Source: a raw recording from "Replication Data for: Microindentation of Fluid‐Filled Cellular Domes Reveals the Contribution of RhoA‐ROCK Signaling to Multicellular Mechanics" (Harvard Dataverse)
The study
The authors culture cell monolayers that form fluid-filled domes, places where the sheet lifts off the dish. They press domes with a micro-tensiometer probe to study multicellular mechanics and RhoA-ROCK signalling. Cell type and species are not stated; a lab sheet in the deposit suggests iPSC-derived choroid-plexus-like epithelium (inferred).

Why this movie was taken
The deposit holds all raw and processed data. Most of its movies are from a dextran permeability assay; this is one of two separate movies from a compression/rupture test, the other labelled 'ruptured'. It shows one live dome in top view, labelled 'indentation' by the authors. No drug is recorded. Green is a single fluorescence channel, inferred to be fluorescent dextran in the medium, in one confocal plane; darker areas would then hold less dye. There is no separate cell marker. The 65 frames are a time series according to the authors' spreadsheet, but frame interval, duration and scale are unknown. When, how deep and how hard the dome was pressed is not recorded, so the pressing may not fall within the frames. The area around the dome is saturated, so brightness changes there cannot be seen; the export is JPEG-compressed and grainy.
Question the movie was meant to answer (inferred): do the dome's outline and the dye signal inside and around it change during the indentation recording, and if so, when and where?

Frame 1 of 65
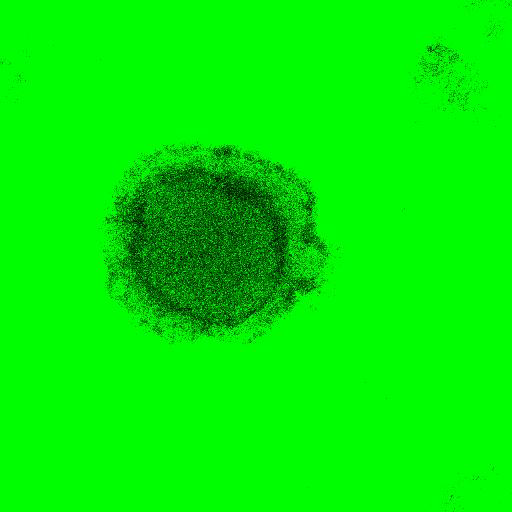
An epithelial sheet has lifted off its dish here and walled off a pocket of fluid, forming a dome. In other dome-forming epithelia, the cells pump ions toward their basal side and water follows by osmosis. Tight junctions hold back leakage, so pressure builds under the sheet and stretches it, while cell-cell adhesions and the actomyosin cortex, tuned by RhoA-ROCK, carry the tension. Pressing on such a dome should raise its internal pressure and test whether the cells deform, contract, leak or tear.

The barrier appears to be holding at the start. The lumen is far dimmer than the saturated medium, as expected if the inferred dextran is kept out. The weak signal within could be a little dye that has entered, or out-of-focus light from the bath. The darkest band, encircling the lumen, is probably the cell wall itself, since living cells exclude dextran and the lumen is slightly brighter. Outside it, a patchy zone ends in an uneven edge with a bulge on one flank, perhaps where the sloping wall and its cells partly displace the dye. A fainter patch away from the dome may be another, lower lifted area. Nothing here shows whether the probe is already touching.

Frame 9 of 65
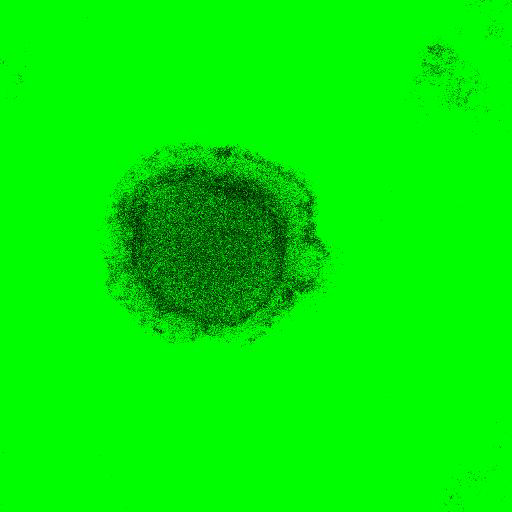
The dome holds steady over this interval, with fluid pressure in the lumen and tension in the cell sheet apparently in balance. The dark band taken to be the cell wall keeps its size and rounded outline, and the bulge on its flank stays put. Small differences in how sharply the band shows are no larger than the grain between neighbouring frames.

The barrier also shows no sign of failing: the lumen stays much dimmer than the bath, with no bright streak crossing the wall as a tear or open junction might produce. A slow seep of dextran too small to rise above the grain can't be excluded. Either the probe has not yet loaded the dome, or it is already held in place and the sheet has settled; a push that flattens only the top could also leave this single plane unchanged. Without a known frame interval, this steadiness can't be read as a rate.

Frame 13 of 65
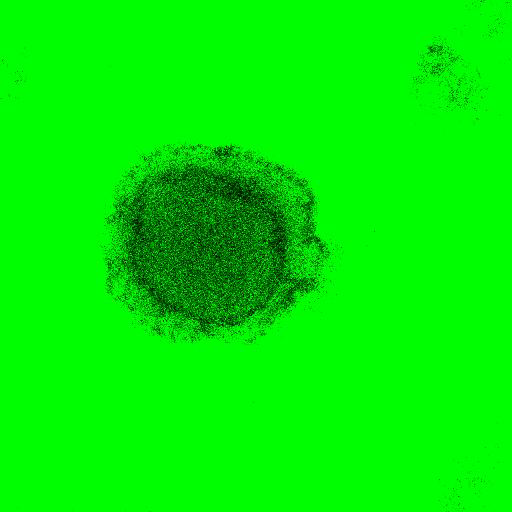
The dome still holds its shape, so the epithelium shows neither a deformation nor an active response in this plane. The presumed cell wall keeps the same outline, and the bulge on its flank stays in place. The band looks more diffuse in places at the end, but its sharpness varies from frame to frame without a trend, so this is not evidence of wall thinning or junctions opening.

The trapped fluid is nearly incompressible, so a push fast enough to outpace leakage should make the side walls bow outward. A strong RhoA-ROCK-driven contraction, or loss of fluid, would instead tend to draw the dome inward. Neither is seen here, which makes a large new load during this interval less likely, though a small or local push at the top could be missed. The lumen also stays dim, so no large breach has let the inferred dextran in.

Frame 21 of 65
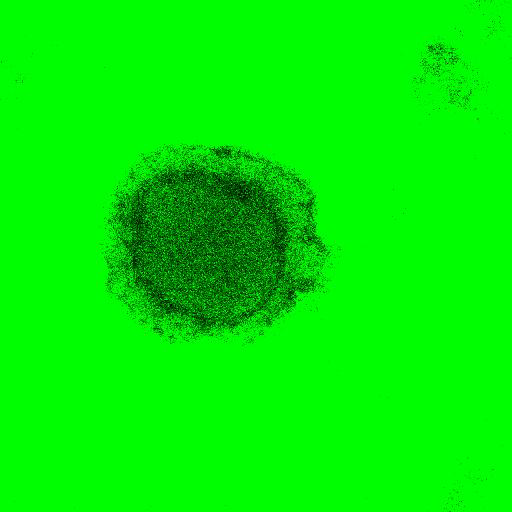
The dome again keeps its shape, so the balance between lumen pressure and sheet tension appears undisturbed in this plane. The presumed cell wall keeps its outline, and the lumen stays as dim as before, with no breach letting in the inferred dextran.

The margins outside the wall hold too. The rim of the flank bulge and the weak dark patches far from the dome keep their strength within the grain, so nothing suggests that the bulge is deflating or that junctions are opening there. These dim margins sit just below saturation, so they would show a small change in focus or overall signal first; their steadiness argues that the focal plane has also held. If the probe has touched the dome, it has moved neither the wall nor the plane enough to see.

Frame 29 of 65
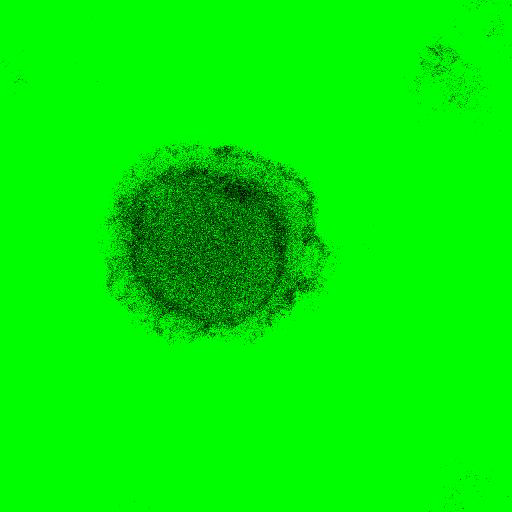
The dome is unchanged beyond the grain, so the cell sheet still appears to balance the pressure of the fluid it encloses. The presumed cell wall keeps its rounded course around the lumen, neither bowing outward as under a new load nor drawing in as in strong contraction or deflation. The lumen stays dim, with no bright path across the wall, so the junctions still seem to exclude most of the inferred dextran.

The rim of the flank bulge remains distinct and in place, with no sign of deflation or a leak there. The flicker in the weak patches away from the dome fits small signal or focus changes better than a cell response. If the probe is already pressing, the sheet is probably carrying a steady load; if it is not, this is the resting state. This plane alone cannot separate the two.

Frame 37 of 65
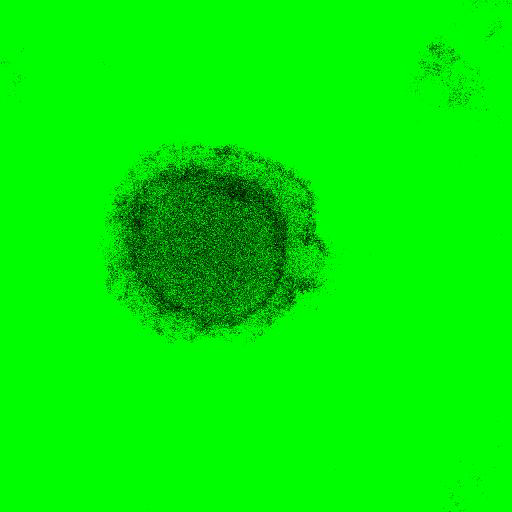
The dome still shows no mechanical response above the noise, so the cell sheet appears to go on balancing its lumen pressure. The presumed cell wall keeps the same course around the lumen, and the flank bulge stays attached in the same place. The band on the side opposite the bulge looks broader and more diffuse in some frames and thinner in others. Because this comes and goes, it is not good evidence of cells thickening, contracting or pulling apart.

The lumen is only about 2% brighter than in the early frames, and the weak patches away from the dome lighten slightly as well. A change shared by separate places fits a small drift in signal or focus better than dextran crossing the junctions, which should brighten the lumen alone. Any push within this interval was therefore either too small or too local to reshape the side wall in this plane, or there was none; a load already being held steadily would look the same.

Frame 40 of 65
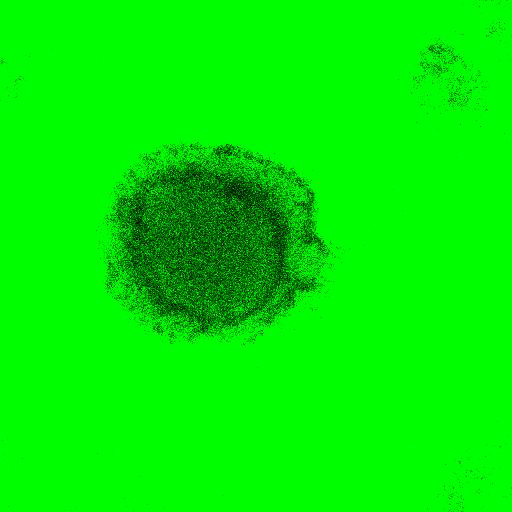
The dome did not visibly change shape over these few frames, so the epithelium still seems to hold its lumen fluid at a steady pressure and tension. The presumed cell wall follows the same course, and the flank bulge keeps its neck and rim. The band facing the bulge looks somewhat broader and softer in the last two frames. With the wall's position unchanged, and similar blurring having come and gone before, this is more likely grain or slight defocus than cells thickening under contraction.

The lumen dims by about 3% in a single step at frame 40, the opposite of what dextran entering through strained junctions would give. The weak patches far from the dome darken at the same frame, so cells clearing dye from the lumen is not a likely explanation. A small loss of signal or shift of the focal plane across the whole field fits better. The barrier therefore shows no sign of failing, whether or not the probe is pressing.

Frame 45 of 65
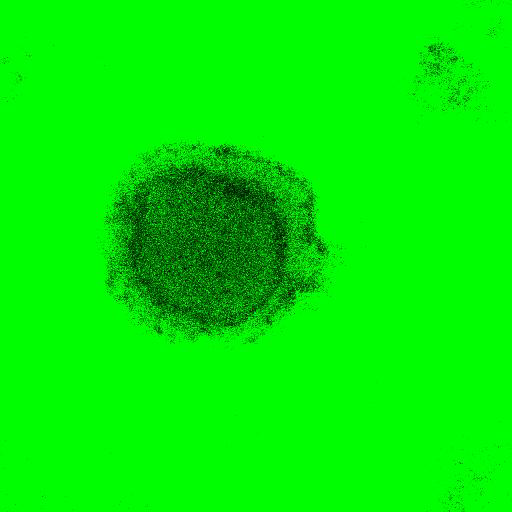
The epithelium again shows no mechanical response above the grain, so lumen pressure and sheet tension still appear balanced in this plane. The presumed cell wall neither bows outward nor draws in, and the flank bulge keeps its place and its neck.

The wall band stands out a little less from the lumen, but its sharpness still varies from frame to frame. Cells contracting or being squeezed should shift the wall's edges, and they have not moved by more than the grain, so slight defocus is likelier.

The lumen stays at the slightly lower level it reached at frame 40, which argues against dextran leaking in through strained junctions. The bulge's rim and the distant patches continue to darken a little. Because separate places change together, a small shift of the focal plane or loss of signal is the likely cause, and bleaching of a trapped dye pool inside the dome alone is not. Neither the dimming nor the softness shows that the probe has loaded the dome.

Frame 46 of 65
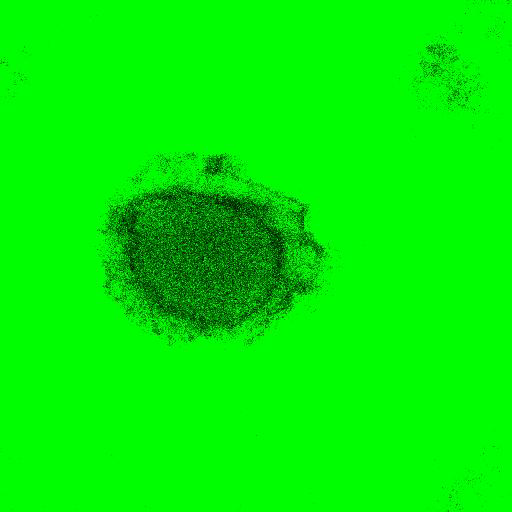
The dome, after 45 nearly still frames, is most probably displaced bodily while this frame is being recorded, and the cell sheet need not have been dented. One side of the presumed wall looks flattened inward, but the wall on both sides of the lumen and the outer margin beyond it are carried the same way at the same level, away from the flank bulge. A push on the sheet should dent the loaded side and leave the far side still or bowed outward. A line-scanned image shows movement of the specimen during a frame as local compression and shear (PMC6201912), and the undisturbed dome shifted line by line reproduces this shape, including the dark spot, which is part of the outer margin carried along.

The displacement reaches about a sixth of the lumen's width and has nearly died away before the lower wall is scanned. The distant patch lies outside the lines affected, so its stillness does not argue against a jolt. The probe touching the dome or culture could have caused it, but the probe isn't visible. A smaller true dent can't be excluded.

The apparent shrinkage of the lumen therefore isn't evidence that fluid moved or escaped. The lumen doesn't brighten beyond its earlier range and the wall shows no gap, so the barrier appears intact.

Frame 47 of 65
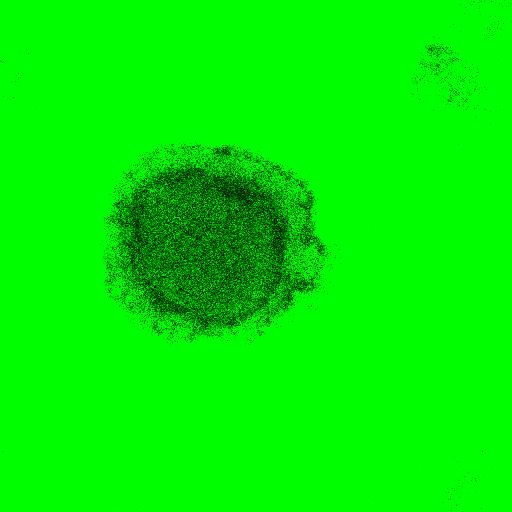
The dome regains its rounded outline completely within the grain, as expected if it was jolted with its surroundings and then came to rest. The presumed wall that looked flattened is back in place, with no residual flatness, and the outer margin and its dark spot return with it. Elastic recoil of a dented sheet, driven by lumen pressure and actomyosin tension, could also restore the shape, but it isn't needed to explain the return.

The dome and the distant patch both come to rest very slightly away from their old positions, by less than 1% of the lumen's width and in the direction of the jolt. That shared offset points to movement of the specimen as a whole.

The lumen recovers the level it had before frame 40, and the distant patches lighten with it, so a return of focus or signal is likelier than dye entering. With no gap in the presumed wall, the barrier seems intact. Nothing here tests fluid escape or a RhoA-ROCK response.

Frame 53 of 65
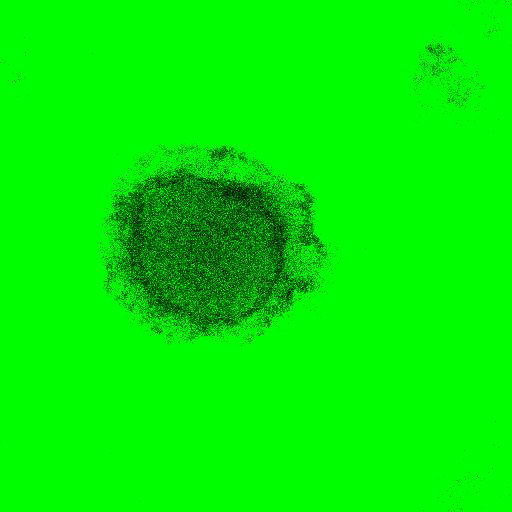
The dome is displaced a second time, more briefly and by less, after holding its rounded shape through frame 52. The presumed wall again looks flattened on one side within a single frame, and the patchy zone outside it appears thinned. As at frame 46, the wall on both sides of the lumen shifts the same way at the affected level, away from the flank bulge, by up to about 8% of the lumen's width. The lower wall and bulge tip, scanned outside that moment, hold nearly still.

This fits another jolt of the specimen during the scan better than a dent in one part of the sheet. A RhoA-ROCK contraction confined to a few cells would not carry the opposite wall and outer margin along with it. Repeated contact by the probe with the dome or culture is a plausible cause, but a guess.

Between the two events the wall showed no creep or tightening, so lumen pressure and tension evidently stayed balanced. The lumen remains dim with no gap in the wall, though a slow dextran leak could be missed.

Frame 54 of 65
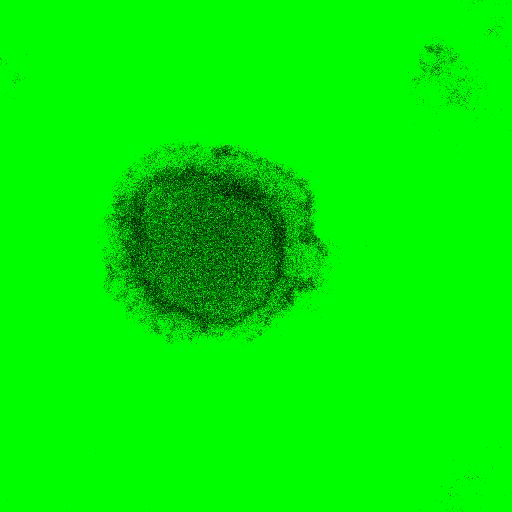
The dome is back to its rounded shape within one frame, as after the first displacement. The presumed wall returns to its earlier course along the whole affected side, including the half nearer the flank bulge, and the patchy zone outside looks filled again. The wall on that half is thick, dark and rather straight, but it was so before either event, so it doesn't show slow relaxation or a probe still in contact.

Return of the specimen to rest explains the change without any cell-driven movement. Elastic recoil of a slightly dented sheet remains possible, but this plane offers no separate sign of it.

The broader wall band on the neighbouring side may only be defocus. The lumen stays dim and the presumed wall shows no clear gap, so the junctions appear intact, though a slow dextran leak remains possible.

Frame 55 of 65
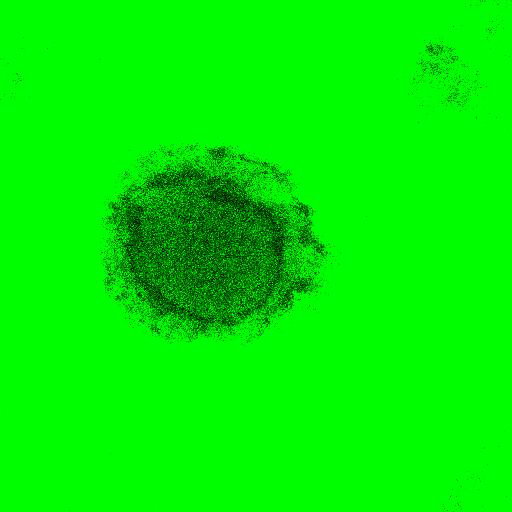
The dome is most probably caught in a third brief displacement, and the kink that appears in its wall need not be a fold in the sheet. Along the half nearer the flank bulge, the presumed wall shifts into a slanting edge and a pocket of bright medium seems to open outside it. At that level the outer margin near the bulge and the wall on the opposite side of the lumen are carried the same way, away from the bulge, by up to about 10% of the lumen's width. The cap of the dome just beyond it moves much less.

Because the image is built line by line, a jolt lasting only part of the scan offsets one narrow level against the next. The undisturbed dome shifted in this way gives the same doubled wall and bright pocket. The kink is therefore not good evidence of cells bunching, or of a probe pressing a patch that had failed to rebound. A small local dent on top of the jolt can't be excluded.

Where the neighbouring wall meets the affected level, the band looks faint for the same reason. No bright path enters and the lumen stays dim, so junctions probably still hold.

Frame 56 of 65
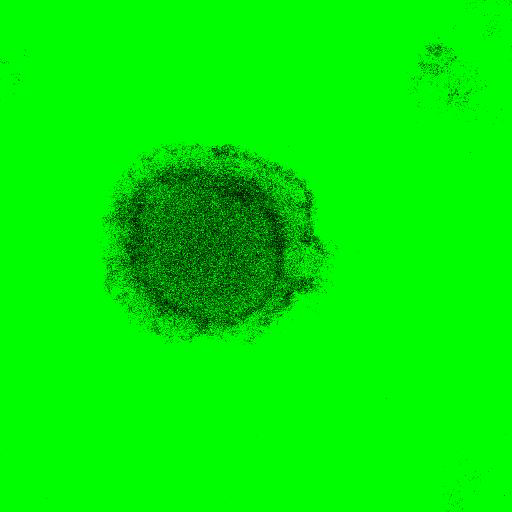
The dome again returns to its rounded outline within one frame, so the third displacement left no resolvable change in the sheet's shape. The apparent kink and the bright pocket outside it are gone, and the outer margin is once more a continuous curve down to the bulge's neck. The specimen coming to rest after a jolt explains this more simply than lumen pressure pushing out a dent.

The presumed wall where the kink appeared is broad and dark, but that stretch had this look from the first frame, so it isn't a trace of loading. The dome and the distant patch rest slightly farther along the direction of the jolts, together about 1% of the lumen's width from where they began, which again points to movement shared by the whole field.

The faint stretch of wall at frame 55 is dark again and the lumen stays dim, as expected if nothing tore; a small leak could still be missed.

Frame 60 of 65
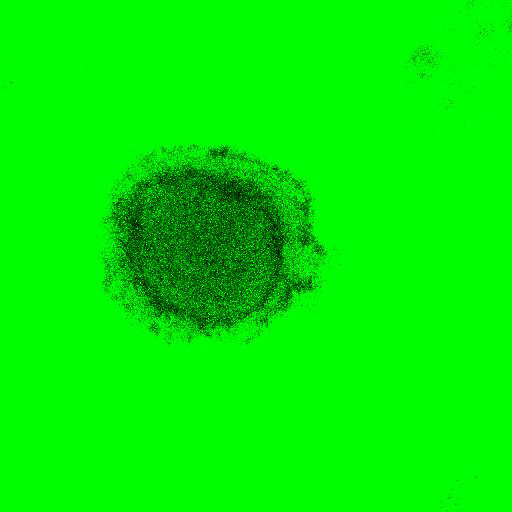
The dome holds its shape for the next three frames, so lumen pressure and sheet tension still appear balanced. The presumed wall neither creeps outward nor tightens, and its long-standing thick, dark stretch is unchanged beyond the grain.

At frame 60 the disturbance falls mainly far from the dome. The weak dark patch shifts by about 10% of the lumen's width and fades, and other faint patches at that level change too. The direction is the same as in the three apparent dents, and the dome's main wall, scanned later, moves only slightly. This probably means that the specimen is jolted again, this time while a distant region is being scanned. It strengthens the view that the earlier events were jolts of the whole culture and not local loads on one side of the dome. The fading could be a brief change of height or focus. The probe knocking or dragging the culture is possible but unseen.

The lumen stays dim, with no sign of a large breach.

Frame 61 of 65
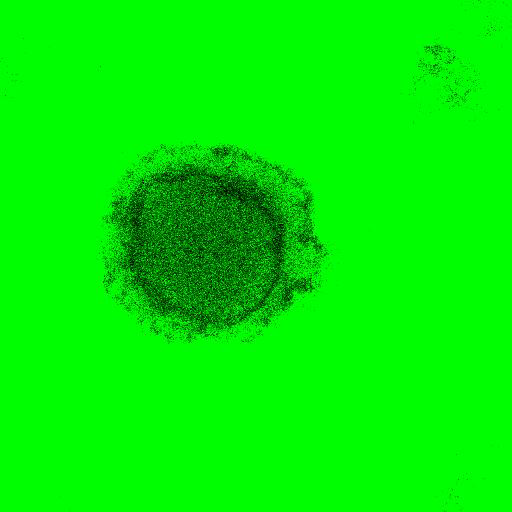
The disturbance at frame 60 is over within one frame, so the lifted area or shadow that forms the distant patch was probably displaced briefly with the specimen and not torn or pulled permanently. The patch returns almost to its former place and regains most of its strength. Both it and the dome now rest about 2% of the lumen's width from where the recording began, in the direction shared by all the jolts.

The presumed wall sharpens around most of the lumen without narrowing it. Cells tightening by RhoA-ROCK contraction should draw the outline inward on all sides; here one side sits slightly inward and the other slightly outward, as a small sideways shift of the whole dome would give. A slight refocus probably explains the sharpening. The dark, rather straight stretch of wall is the same feature seen since the start, so it isn't a trace of loading. The lumen stays dim and the sharper wall shows no clear gap, supporting an intact barrier in this plane.

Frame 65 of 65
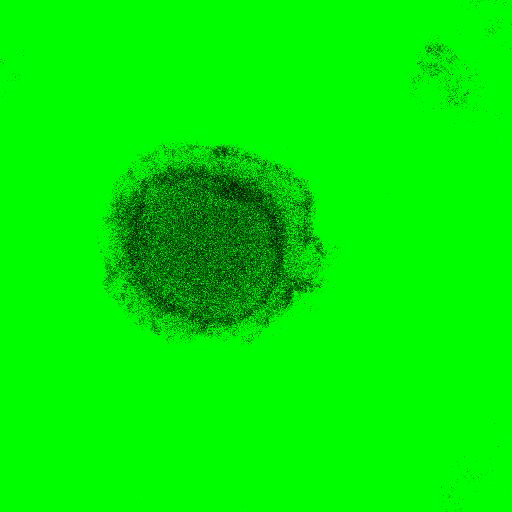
The dome ends the recording inflated and stable, so the cell sheet still balances its lumen pressure after four brief disturbances. The presumed wall neither creeps outward nor tightens through these frames. Its softer, broader band at the end comes without a clear shift of the outline, so slight defocus is likelier than contraction. The distant patch and flank bulge hold their places relative to the dome, so the sheet kept its overall arrangement and the small lasting offset belongs to the whole field.

The thick, dark stretch of wall persists in every frame. Since it was present before any disturbance, it is probably a standing fold or a thicker group of cells, not a residue of loading.

The lumen is about 2–3% brighter in these frames than at the start and falls back partly in the last one. The bulge and the distant patches have lightened as well, so focus or signal drift is likelier than dextran entry. There is no bright path across the wall. No rupture or large leak is therefore visible; slow leakage, and any RhoA-ROCK response, remain untested here.

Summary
The epithelial sheet encloses a fluid-filled dome. In other dome-forming epithelia, ion and water transport inflates the lumen, tight junctions retain the fluid, and adhesions and actomyosin carry the tension. Here, the presumed wall stayed still beyond the grain through frame 45, fitting a balance between pressure and tension.

At frames 46, 53 and 55 one side of the dome looks dented, with full return at 47, 54 and 56. At 60 a similar shift appears far from the dome and reverses at 61. In all four, structures scanned at the affected level move in the same direction, by about 8–17% of the lumen's width; at the dome, this carries both walls and the outer margin. The undisturbed dome, shifted line by line, largely reproduces the three apparent dents. They are therefore most probably jolts of the whole specimen caught partway through a scan, an effect known in line-scanned imaging (PMC6201912), and not dents in the sheet. The dome and the distant patch end together about 2% of the lumen's width from where they began. A smaller true dent, or probe contact as the cause of the jolts, can't be excluded; no probe is identified.

The lumen stayed dim, with no visible gap in the wall. Frame interval is unknown, so rates are too.

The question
The movie answers it partly. The outline changes only within frames 46, 53 and 55, and mostly or wholly because the specimen moved during the scan; no lasting deformation follows. The apparent thinning of the patchy zone outside the wall has the same cause. Inside, the inferred dextran signal changes by only about 2–4%: up slightly by frame 37, down at 40–45, back at 47 and 2–3% above the start at the end. Patches far from the dome change in step, so focus or signal drift is likelier than leakage. By contrast, in the dataset's other dome, labelled ruptured, the signal in the dome nearly doubles over 74 frames while its surroundings dim. No rupture or large leak is therefore seen here. Slow leakage, change in the saturated bath, events at the dome's top, probe force, elastic recoil and RhoA-ROCK activity cannot be judged.

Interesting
1. The four jolts share one direction and leave small lasting offsets. The probe knocking or dragging the culture is a guess; a stage or bench disturbance would look the same. Beads fixed to the dish, a logged probe position and faster scanning would separate movement of the specimen from bending of the sheet.

2. The wall has a thick, dark stretch from the first frame to the last. It may be a standing fold or a thicker group of cells. Its presence is clear, but its nature and any mechanical role are guesses. Membrane and F-actin labelling in a volume would show it, and controlled dents there and elsewhere, with and without ROCK inhibition, would test whether it guides bending.

3. The lumen and distant patches dim together at frame 40, just before the first jolt, and recover at 47. An axial shift of the specimen, perhaps as something touched it, is possible; a change in signal strength would look similar. Confidence is low. Repeated volumes with an unsaturated reference dye and an unpressed control would distinguish these.

